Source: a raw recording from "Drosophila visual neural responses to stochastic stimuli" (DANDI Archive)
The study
The authors image neurons of the motion-detection circuit in the optic lobe of living fruit flies by two-photon microscopy during visual stimulation. They alter ion channel expression in single cell types to ask how input timing relates to the speed tuning of the direction-selective T4 and T5 cells.

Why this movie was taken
It is one of many recordings, collected to compare responses of cell types in control and manipulated flies. This female fly expresses the bacterial sodium channel NaChBac in Tm3, an excitatory medulla input to T4. Tm3 also carries the calcium sensor GCaMP6f (brighter when calcium rises; 930 nm excitation). One grey panel shows fluorescence. The clip is an excerpt (raw frames 4707-5486 of 11577), 0 to 59.69 s, 195 frames about 0.31 s apart, each averaging 4 raw frames, so fast changes are blurred. Times assume 13 Hz; the series header says 3 Hz, taken to be an error. The frames seem already motion-corrected, so black margins or jumps may appear; stripes or uniform flicker are probably stray stimulus light. Contrast is fixed, 1 px smoothing. Scale, orientation and the stimulus shown at each moment are not recorded. The clip was not chosen for its content and may be uneventful.

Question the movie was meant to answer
How does calcium in Tm3 neurons expressing NaChBac vary over time during a visual stimulus session?

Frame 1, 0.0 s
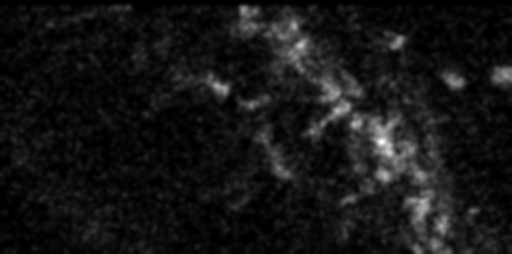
Tm3 neurons are columnar cells repeated across the fly's medulla. From other work, each takes input in the outer medulla, largely from L1, responds to light increments, and releases acetylcholine in layer M10 onto T4 dendrites, with a further terminal in the lobula. T4 computes direction by comparing inputs that differ in position and timing, so Tm3's speed matters. NaChBac, a voltage-gated sodium channel that inactivates slowly, should add depolarising current and could make Tm3 responses larger or longer; the opposite is also possible, because in fly Kenyon cells it reduced odour-evoked calcium (PMC12487611). GCaMP6f reports the resulting calcium, smoothed by its own kinetics of some hundreds of milliseconds.

Here the Tm3 processes form an oblique, patchy band of clustered varicosities, probably one arbor layer cut across several columns. Thin neurites leave the band on one side, and compact spots lie apart on the other; these may be cell bodies or other branches, which a single plane cannot settle. The sensor is visible throughout the band, with one cluster in the close-up clearly brightest. That could mean higher calcium there, but also more sensor or more membrane in focus. With no earlier frame and no known stimulus, this image sets a reference; whether these cells are resting or responding must come from later changes.

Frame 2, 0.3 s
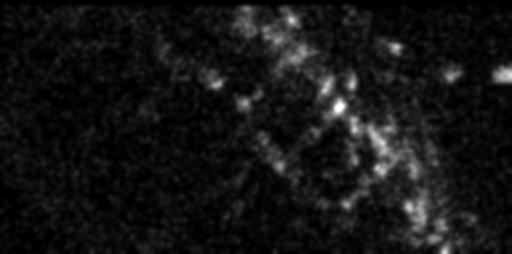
Calcium may have shifted between individual Tm3 varicosities, but the population shows no shared rise. The cluster that was brightest has faded into a more even, elongated process, while a neighbouring varicosity along the band has become compact and is now the brightest. A light increment reaching one column before another could produce such opposite changes, and GCaMP6f can brighten this quickly, though it usually decays more slowly.

A small movement of the brain is at least as likely: outlines change across the whole band, some neurite segments appear while others vanish, and the detached spots change shape too. Calcium alters the brightness of a process, not its form, so the focal plane has probably cut the arbors at a slightly different depth. The brightening counts as a response only if the same varicosity stays bright, or brightens again, with its surroundings unchanged. Nothing yet isolates an effect of NaChBac.

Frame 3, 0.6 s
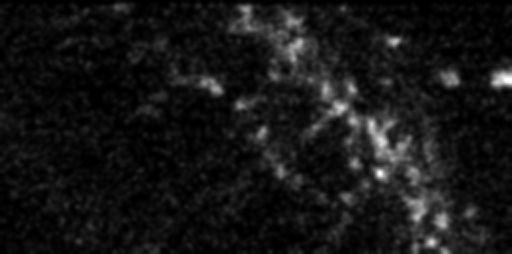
The Tm3 population still shows no shared calcium rise, and the varicosity that stood out at 0.3 s has not passed the test set then. Within one interval it has dimmed and broadened, while the thin neurite leaving it has become continuous, as if more of that branch now lies in the focal plane. Its neighbours have also changed outline, and a compact varicosity farther along the band is now among the brightest in the band.

A calcium transient could fade this fast only if it were brief, because GCaMP6f in fly neurons usually decays over several hundred milliseconds, and a slowly inactivating channel such as NaChBac would, if anything, be expected to prolong it. Loss of brightness together with a changed shape therefore points more to slight brain movement, with photon noise adding to it. Weak, local activity remains possible, but these three frames give no evidence of a visual response.

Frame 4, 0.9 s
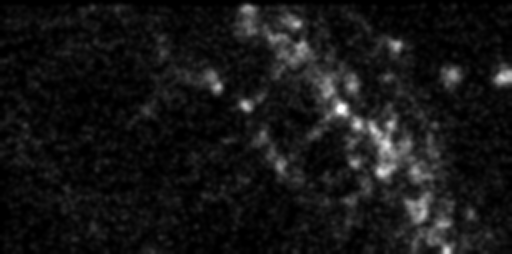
One Tm3 varicosity, the one where the thin neurite joins the band, has brightened again, as it did at 0.3 s, while the population still shows no shared calcium rise. It meets only half of the earlier test. The same bouton has returned to high signal, but its surroundings have not held still: it has shrunk from a broad patch to a compact spot, its neurite has become fainter and more broken, and the two processes beside it have blurred.

Bright and compact, then dim and broad, then compact again is what a bouton would show if the brain rocked slightly through the focal plane. Repeated brief calcium entry in this one column, driven by a flickering stimulus, is also possible, but the fall at 0.6 s was fast for GCaMP6f. The next bouton along the band is only slightly brighter and more compact, so there is no clear spread between columns, and no prolonged signal that might suggest NaChBac.

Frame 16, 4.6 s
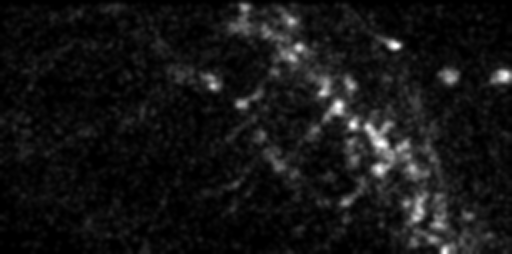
The Tm3 population holds a roughly steady calcium level over these four seconds, with no shared rise or fall that would mark a common response to light. The bouton at the neurite junction stays among the brightest through 4.0 s and is only slightly dimmer at 4.6 s, so the dip at 0.6 s looks like the exception, and the rocking I suggested at 0.9 s is not a sustained rhythm. A lasting bright signal fits a bouton rich in sensor or well in focus; tonically raised calcium, which NaChBac could favour, is possible but needs a control fly to test.

Farther along the band, a forked process becomes more distinct by 2.2 s and remains so. The detached spot nearest the band brightens by 4.6 s while a thin fibre is visible joining it, so it belongs to a neurite. Because fine branches sharpen and come and go, a slight focal shift explains these gains at least as well as calcium entry.

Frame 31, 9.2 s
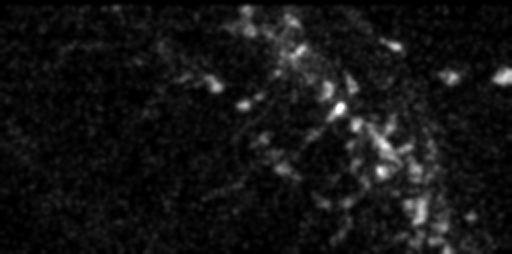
The Tm3 population stays near the same calcium level, varying by less than about a tenth, with no wave passing from column to column. The clearest change is in the detached spot nearest the band. It stays about 30% above its usual level until 5.5 s, returns to baseline by 6.2 s, and rises more weakly again at 7.4 to 7.7 s. A fast onset with a decline over about a second is what brief calcium entry would look like through GCaMP6f. However, the whole tissue is displaced sideways, by roughly a tenth of a bouton's width, during the first of these rises, so movement bringing the spot into better focus explains it at least as well.

The junction bouton remains bright throughout, so its slight dimming at 4.6 s did not begin a decline. The forked process dips in a single frame at 5.5 s and otherwise stays within its frame-to-frame scatter.

In other neurons NaChBac can sustain depolarisations beyond 100 ms (PMC12487611). No clear plateau of that kind appears here, though Tm3 may not be strongly driven now. Small, unsynchronised responses to rapid random light changes would be hidden by noise.

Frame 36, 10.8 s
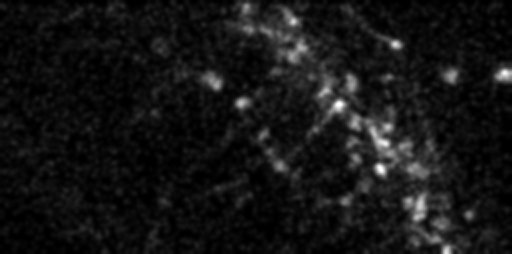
The Tm3 population dims slightly together, by about 5%, rather than showing a shared calcium rise. The junction bouton and the bouton beside it are each about a tenth below their usual level from 9.5 s, the first recovering by 10.5 s and the second still low at 10.8 s. A fall in resting calcium could do this, but so small a change shared by boutons and fibres could equally come from a slight shift in focus or light level.

The anatomy becomes clearer. At 10.5 s the forked process runs on, bends sharply and reaches the bouton beside it, so the two may be one branch of a single Tm3 cell, although overlap of two neurites in this plane is possible. By 10.8 s the bend is less distinct and the bouton compact, but that bouton gains only a little over its usual level in one frame, which noise alone can give.

The detached spot nearest the band again shows its connecting fibre. Nothing here has the fast onset or the sustained signal that a response prolonged by NaChBac would need.

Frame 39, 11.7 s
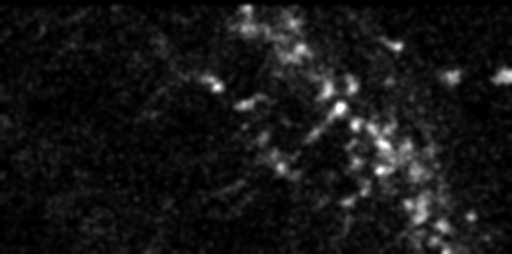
The Tm3 population recovers from its small dip, brightening together by about a tenth between 11.1 and 11.7 s. The bouton next to the junction bouton follows the same course: about a tenth below its usual level until 10.8 s, it is compact and slightly above it from 11.1 s, a gain of some 15 to 20%. Because unrelated boutons gain similar amounts, this is not a response of one branch. A weak calcium rise shared by many columns is possible, as a change of light across the visual field might produce, but a small improvement in focus would also sharpen and brighten everything at once.

The rise is very modest for Tm3. Light responses reported by GCaMP6f would be expected to stand well above the noise, and this one is close to it.

The curved link from the forked process to its bouton is visible again from 11.1 s, which favours one branch, and its weakness at 10.8 s was probably noise or focus. The junction bouton is back at its usual level as its neurite becomes continuous again.

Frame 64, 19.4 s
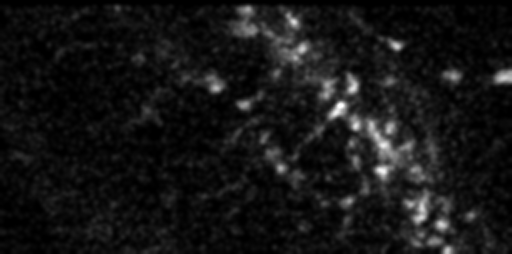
The Tm3 population eases back from its slight brightening at 11.7 s and then keeps about the same calcium level, with no further shared rise and no activity passing from column to column. The junction bouton stays bright throughout, so its signal is a stable feature of this cell: high sensor content, good focus or raised resting calcium.

The bouton at the end of the forked process looks ragged at 12.9 and 18.2 s and compact at 14.2, 16.9 and 19.4 s, but its signal averaged over a second or more is the same in each of these periods to within a few per cent. Such single-frame differences are what the limited number of photons from a small bouton produces. They have neither the fast rise nor the gradual decay of a GCaMP6f transient, and they do not show calcium changing within the branch.

The bouton beside the junction keeps the small gain it made by 11.7 s, staying a few per cent above its usual level. This is too slight to call a NaChBac-like plateau, although responses much smaller than a third of a bouton's signal could be missed here.

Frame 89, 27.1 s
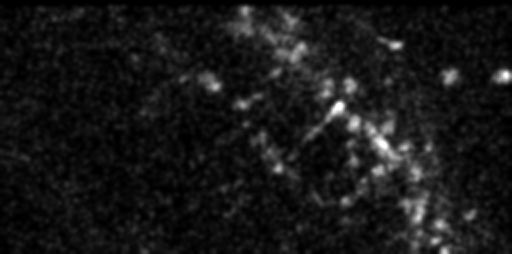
The Tm3 population holds a similar calcium level, with no shared rise and no spread between columns. The junction bouton stays bright throughout, as before.

Two faint spots well out on the neurite side become just visible from about 20.6 s, the farther one reaching roughly twice its usual weak signal at 21.5 s, and both are lost again by 22.5 s. Calcium rising in two separate dim varicosities could do this. The whole tissue is displaced slightly sideways over the same second, however, so structures lying just outside the focal plane may have been carried into it.

The forked process shows no lasting change. Its bouton averages its usual level to 26.8 s, then dips by about 15% in one frame at 27.1 s while the stem is correspondingly brighter; a single frame cannot tell calcium from noise here. A beaded fibre runs between the bouton and a small varicosity on the neurite side of the band, which suggests the bouton is a swelling along a neurite rather than its end, although two cells could overlap here. Nothing resembles a NaChBac plateau.

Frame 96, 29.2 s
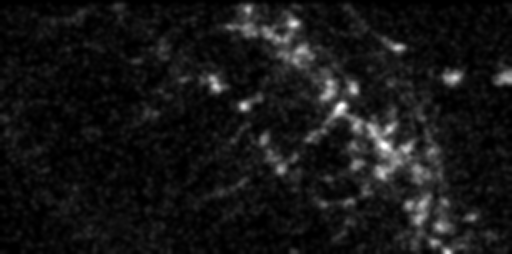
The Tm3 population again shows no shared calcium rise, and the fork's bouton recovers from its dip at 27.1 s without a sustained response. It is back to about its usual level at 27.4 s, dims again at 28.0 s, recovers at 28.3 s and is slightly low from 28.9 to 29.2 s. GCaMP6f could brighten this quickly, but calcium would then decay over several hundred milliseconds instead of reversing from frame to frame, and a response prolonged by NaChBac would be smoother still. Photon noise from a small bouton is the simplest explanation, with small focus changes adding to it.

The beaded fibre beyond the bouton and the stem also look stronger or weaker in single frames, without an ordered sequence that would mark calcium spreading along the branch.

The junction bouton dims slightly from 28.9 s, and by 29.2 s a thin link runs from it past the neighbouring bouton toward the fork. These parts may therefore belong to one Tm3 arbor, although neurites of adjacent cells could overlap here.

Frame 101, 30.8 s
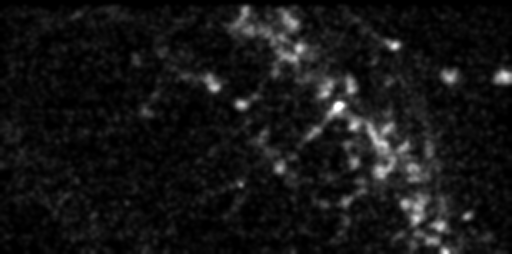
The Tm3 population still shows no shared calcium rise. The bouton beside the junction brightens by about 30% in one frame at 29.8 s, the largest single-frame change it has shown, but it is back at its usual level by 30.2 s. A real calcium transient reported by GCaMP6f should linger over several hundred milliseconds, and NaChBac would if anything lengthen it, so a rise and complete fall within two intervals is too fast to be convincing. Among many boutons followed for this long, one such outlier is also expected from noise.

The bright swelling on the fork's stem is slightly below its usual level at 30.5 and 30.8 s. Its bouton sharpens and softens without a trend, and at 30.8 s a curved link again joins it to the stem. The returning links make one continuous Tm3 arbor more likely, though not certain. The junction bouton is near its usual level from 29.5 s, so its slight dimming at 28.9 s was temporary.

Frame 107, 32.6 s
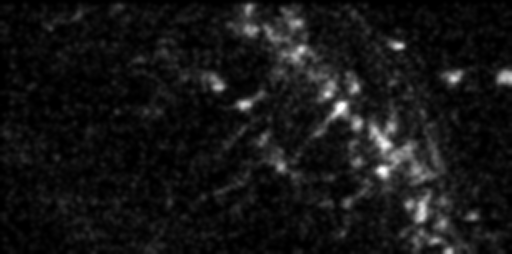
The Tm3 population shows no strong shared calcium rise, but the two parts of the forked branch brighten slightly together. The stem is about 5% above its usual level from 31.1 s, and the bouton reaches nearly 10% above from 31.7 s; both remain so at 32.6 s, with the population as a whole also a few per cent higher. Calcium rising in both parts of one branch could do this, and NaChBac might sustain it, but there is no sharp onset, and a change this small shared with the rest of the band could come from focus or light level.

The curved link between stem and bouton blurs into a diffuse patch by 32.6 s, while thin fibres look sharper along the outer edge of the band and on its neurite side. A slight tilt of the arbor could bring both swellings into better focus together. The junction bouton stays bright without a lasting rise, and any link to light remains untested.

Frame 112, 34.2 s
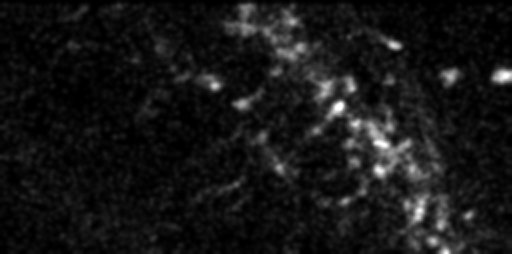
The Tm3 population is a few per cent brighter than usual across these frames, peaking at about 8% at 33.2 s, when the fork's stem, its bouton, the bouton beside the junction and the middle detached spot all look bright and compact. The gain does not vanish afterwards: the fork's bouton is still bright at 33.5 s and the population remains about 5% above its usual level through 34.2 s. A weak response shared across columns could do this, but the unlabelled background brightens by a few per cent as well, so a small change in stray or collected light may account for much of it. Nothing here has the size or the onset expected of a strong Tm3 response.

The junction bouton barely changes. By 34.2 s the fork's bouton has a link that appears to run straight on into the fork's other arm, meeting the end of the stem. The stem and bouton may therefore belong to two crossing neurites, which weakens my earlier single-branch reading. The stem's bright part has shortened, without a clear calcium trend.

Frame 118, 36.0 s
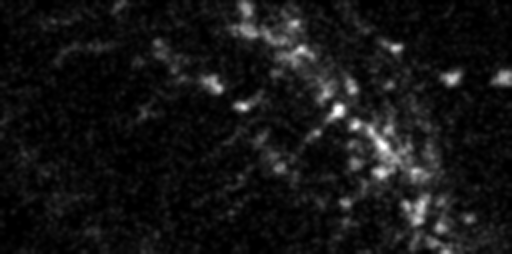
The Tm3 population is at its brightest so far, about 6% above its usual level from 34.2 to 35.7 s and about 15% above it in one frame at 34.8 s. The detached spot nearest the band rises by about 35% at 34.5 s and declines to baseline by 35.4 s, and the cluster farther along the band rises by a similar amount at 34.8 s. The spot's fast rise and gradual fall resemble brief calcium entry seen through GCaMP6f. Two things argue for caution. The unlabelled background also brightens, so part of the shared gain is light and not calcium. The tissue is displaced sideways during these same frames, as it was when this spot brightened at 4.6 s, so the spot probably comes into better focus whenever the brain moves that way.

The fork's bouton looks compact in some frames and broader in others, but these reversals are no more regular than noise. The straight crossing at 34.2 s does not return clearly, so two crossing neurites remain only a possibility. The junction bouton stays bright, with no NaChBac-like plateau.

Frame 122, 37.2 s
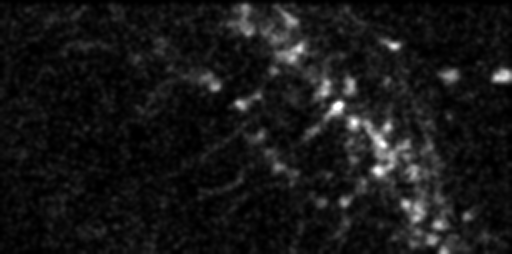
The Tm3 population settles back toward its usual level, and the small changes within the band do not move together as a common light response would. The fork's bouton is broad at 36.3 s, compact and bright at 36.6 s, broader and dimmer at 36.9 s, then compact again. Reversals this quick are too fast for calcium decaying through GCaMP6f and are within the noise of so small a structure.

The bouton beside the junction blurs until 36.6 s and is compact and bright by 37.2 s, while the cluster farther along the band changes from a rod to separate spots. The middle detached spot steps down by about a fifth at 36.6 s and stays low, as does a small varicosity on the neurite side of the band, without the farther detached spot following; a local calcium fall or a loss of focus could cause that.

At 37.2 s a hooked link again joins the fork's bouton to its stem, favouring one branch over crossing neurites. The junction bouton stays bright, with no onset suggesting a NaChBac-prolonged response.

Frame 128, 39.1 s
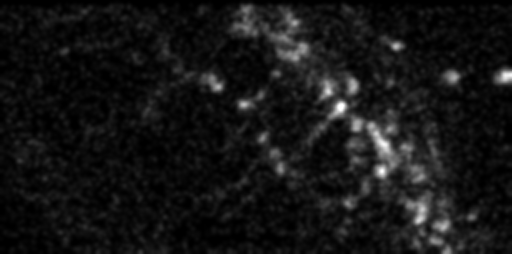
The Tm3 population again keeps a steady calcium level with no shared rise, and the changes stay within a few processes. The fork's bouton is slightly weak at 37.8 and 38.2 s, by less than a tenth, and a little above its usual level from 38.5 s. This is no larger than its ordinary frame-to-frame scatter, so it gives no evidence of calcium leaving and re-entering the branch. The middle detached spot and the small varicosity on the neurite side stay dimmer, as they have since 36.6 s; a change lasting seconds in these two and not in their neighbours suggests a small, lasting shift in focus, though lower calcium is possible.

The straight crossing of 34.2 s reappears at 38.8 s: the bouton's link runs on into the fork's other arm, while the stem seems to continue past it. This revives the idea of two crossing neurites, and my preference for one branch at 37.2 s was too strong. If they are separate, stem and bouton need not share calcium.

The junction bouton stays bright, with no NaChBac-like plateau beginning, though its neurite is fainter by 39.1 s.

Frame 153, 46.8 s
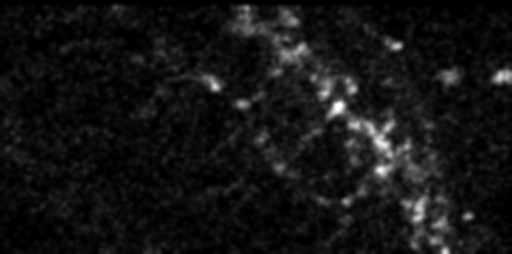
The Tm3 population holds its calcium level for nearly eight more seconds, a few per cent lower than before, with no shared rise. The fork's stem is weak in several frames, by about 15% at 41.5 s, and looks like a compact swelling at 43.1 s. Its signal then is only at its usual level, however, so the same light has been gathered into a rounder outline and no calcium peak is shown. In the next half second, at 43.7 s, stem and bouton are both dim, the bouton by about a fifth.

The fork's bouton averages about 5% below its usual level from 39.4 to 43.7 s and is near it again from 44.3 s. This slow, slight change could be lower resting calcium, but a small focus change is as likely. A hooked link joins the bouton to the stem at 43.1 and 45.5 s, which again favours one branch over the crossing neurites I revived at 39.1 s. The bouton beside the junction also looks continuous with the stem at 45.5 and 46.8 s, supporting a larger single arbor, although overlap remains possible.

The junction bouton stays bright, with no onset of a NaChBac-like plateau.

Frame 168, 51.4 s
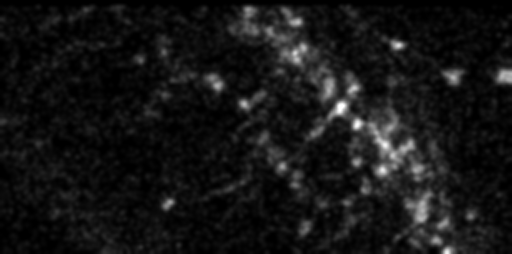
A set of previously dim Tm3 structures brightens gradually while most of the population keeps its usual level. Two spots well out on the neurite side, briefly and faintly seen at 21.5 s, grow from 48.6 s to about three to four times their earlier weak signal by 51.4 s, the farther one compact and bright. The outer part of the band beside the fork begins to brighten with them, by about a quarter. Slow calcium build-up in a subset of processes is possible, and NaChBac could favour it. However, the whole tissue shifts steadily sideways from about 49 s by up to a tenth of a bouton's width, so a slow drift that also changes depth, carrying new processes into focus, is the more likely cause.

The population as a whole dips by nearly a tenth at 48.3 s, along with the background, and has recovered by 49.8 s. The fork's bouton keeps its average level. The bouton beside the junction is separated from the stem from 47.4 to 50.5 s, so the continuity I noted at 46.8 s is weak evidence for one larger arbor. The junction bouton stays bright, with no plateau onset.

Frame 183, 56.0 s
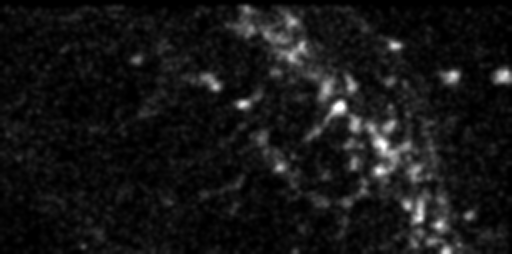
The group of dim Tm3 structures reaches its peak and then fades, the largest change in the movie so far. The two far spots peak between 52.9 and 53.8 s at about five to six times their earlier weak signal. The outer part of the band beside the fork rises by more than half, and several faint spots on the neurite side brighten with them. All decline from about 53.8 s and are near baseline by 55.1 s. Meanwhile the established bright boutons stay within about 5% of their usual level.

Calcium could rise like this in one subset of Tm3 processes, prolonged by NaChBac, and it counts for that view that nothing clearly dims as the others brighten. However, the rise takes four to five seconds and the fall about one, the reverse of what GCaMP6f usually gives after brief activity. The whole tissue is also displaced most at the peak and returns as the spots vanish. A slow movement through depth that reversed is therefore more likely, and not the one-way drift I implied at 51.4 s.

The fork's junction resembles crossing neurites at 54.5 s and a hooked link by 55.4 s, so one branch or two remains unsettled. The junction bouton stays bright.

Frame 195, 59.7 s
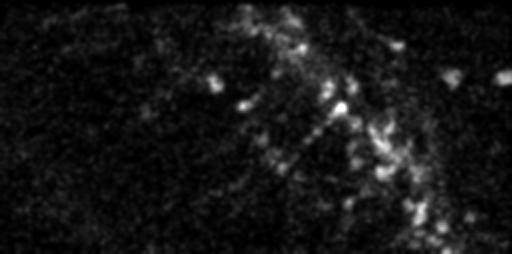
The Tm3 population ends the excerpt near the calcium level it kept from about 1 s, still with no shared rise. The junction bouton softens slightly at 57.2 to 57.8 s and is bright again from 58.5 s. Its thin neurite can now be followed farther, at 57.8 s and again as a beaded line at 59.7 s, toward a swelling on the neurite side, which suggests one process links them, though they may only overlap.

The fork's bouton dims by about 15% at 57.8 s, recovers at 58.5 s and dips again at 58.8 s, within its usual scatter. The two far spots do not return, which fits a movement that has ended.

Over this minute, no Tm3 process shows a response clearly separable from noise and tissue movement, nor a NaChBac-like plateau. This is not simply a limit of the method: in a control fly and two other NaChBac flies recorded the same way, the Tm3 band repeatedly brightens together to two or three times its low level. These cells were therefore probably not driven, or could not respond, during this excerpt. Choosing between those needs the stimulus record.

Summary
Tm3 neurons carry light-increment signals through the medulla and, from other work, excite T4, which compares inputs differing in position and timing. NaChBac should add slow depolarising current, and GCaMP6f reports the resulting calcium. Here the Tm3 processes form a band of boutons with thin neurites. From about 1 to 59.7 s the population kept a similar calcium level, its mean mostly within a tenth of the median, with no strong shared rise and no activity passing between columns.

The junction bouton dimmed at 0.6 s, then stayed bright with only small dips. The forked branch flickered from frame to frame, but averaged over a second or more it stayed within about a tenth of its usual level. The detached spot nearest the band brightened by about a third at 4.6 and 34.5 s. Two far spots and the outer part of the band brightened slowly from 48.6 s, peaked near 53 s and faded by 55.1 s. The tissue moved sideways during all three of these changes, so movement explains them better than calcium, though local calcium entry remains possible.

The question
The movie answers the question only partly. These NaChBac-expressing Tm3 processes had no large calcium change shared across the field. The silence is informative: a shared rise of about a fifth lasting a second would probably have been detected, and in a control fly and two other NaChBac flies of the same study the Tm3 band repeatedly reached two to three times its low level. Tm3 here was probably not being driven, or this plane or fly was unresponsive. NaChBac alone does not silence Tm3, since the other two flies respond, although in Kenyon cells it lowered odour-evoked calcium (PMC12487611).

It cannot show whether NaChBac alters Tm3 responses, because the stimulus times are unknown, averaging hides fast events, and a few flies seen without their stimuli are not a controlled comparison. Single-bouton transients below about 30% could be present yet undetected.

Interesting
1. The junction bouton stays among the brightest structures for nearly the whole minute. It could have raised resting calcium, perhaps from NaChBac, or simply more sensor or better focus. Confidence in its persistence is high, in the cause low. Co-expressing a calcium-insensitive red marker and comparing control flies would test this.

2. The far spots and the outer band rise together over four to five seconds and fall in about one (48.6 to 55.1 s), while established boutons hold steady. The sideways displacement and slow rise favour a movement through depth; the lack of matching losses leaves calcium in a subset of Tm3 cells possible. Confidence in the event is high, in its cause moderate. Volumetric imaging with a red marker would decide.

3. The detached spot nearest the band is joined by a fibre (4.6 and 29.2 s), so it is probably a swelling on a neurite rather than a cell body, perhaps in another Tm3 layer. Confidence is moderate for the neurite and low for the layer. A z-stack with a layer marker would settle both.

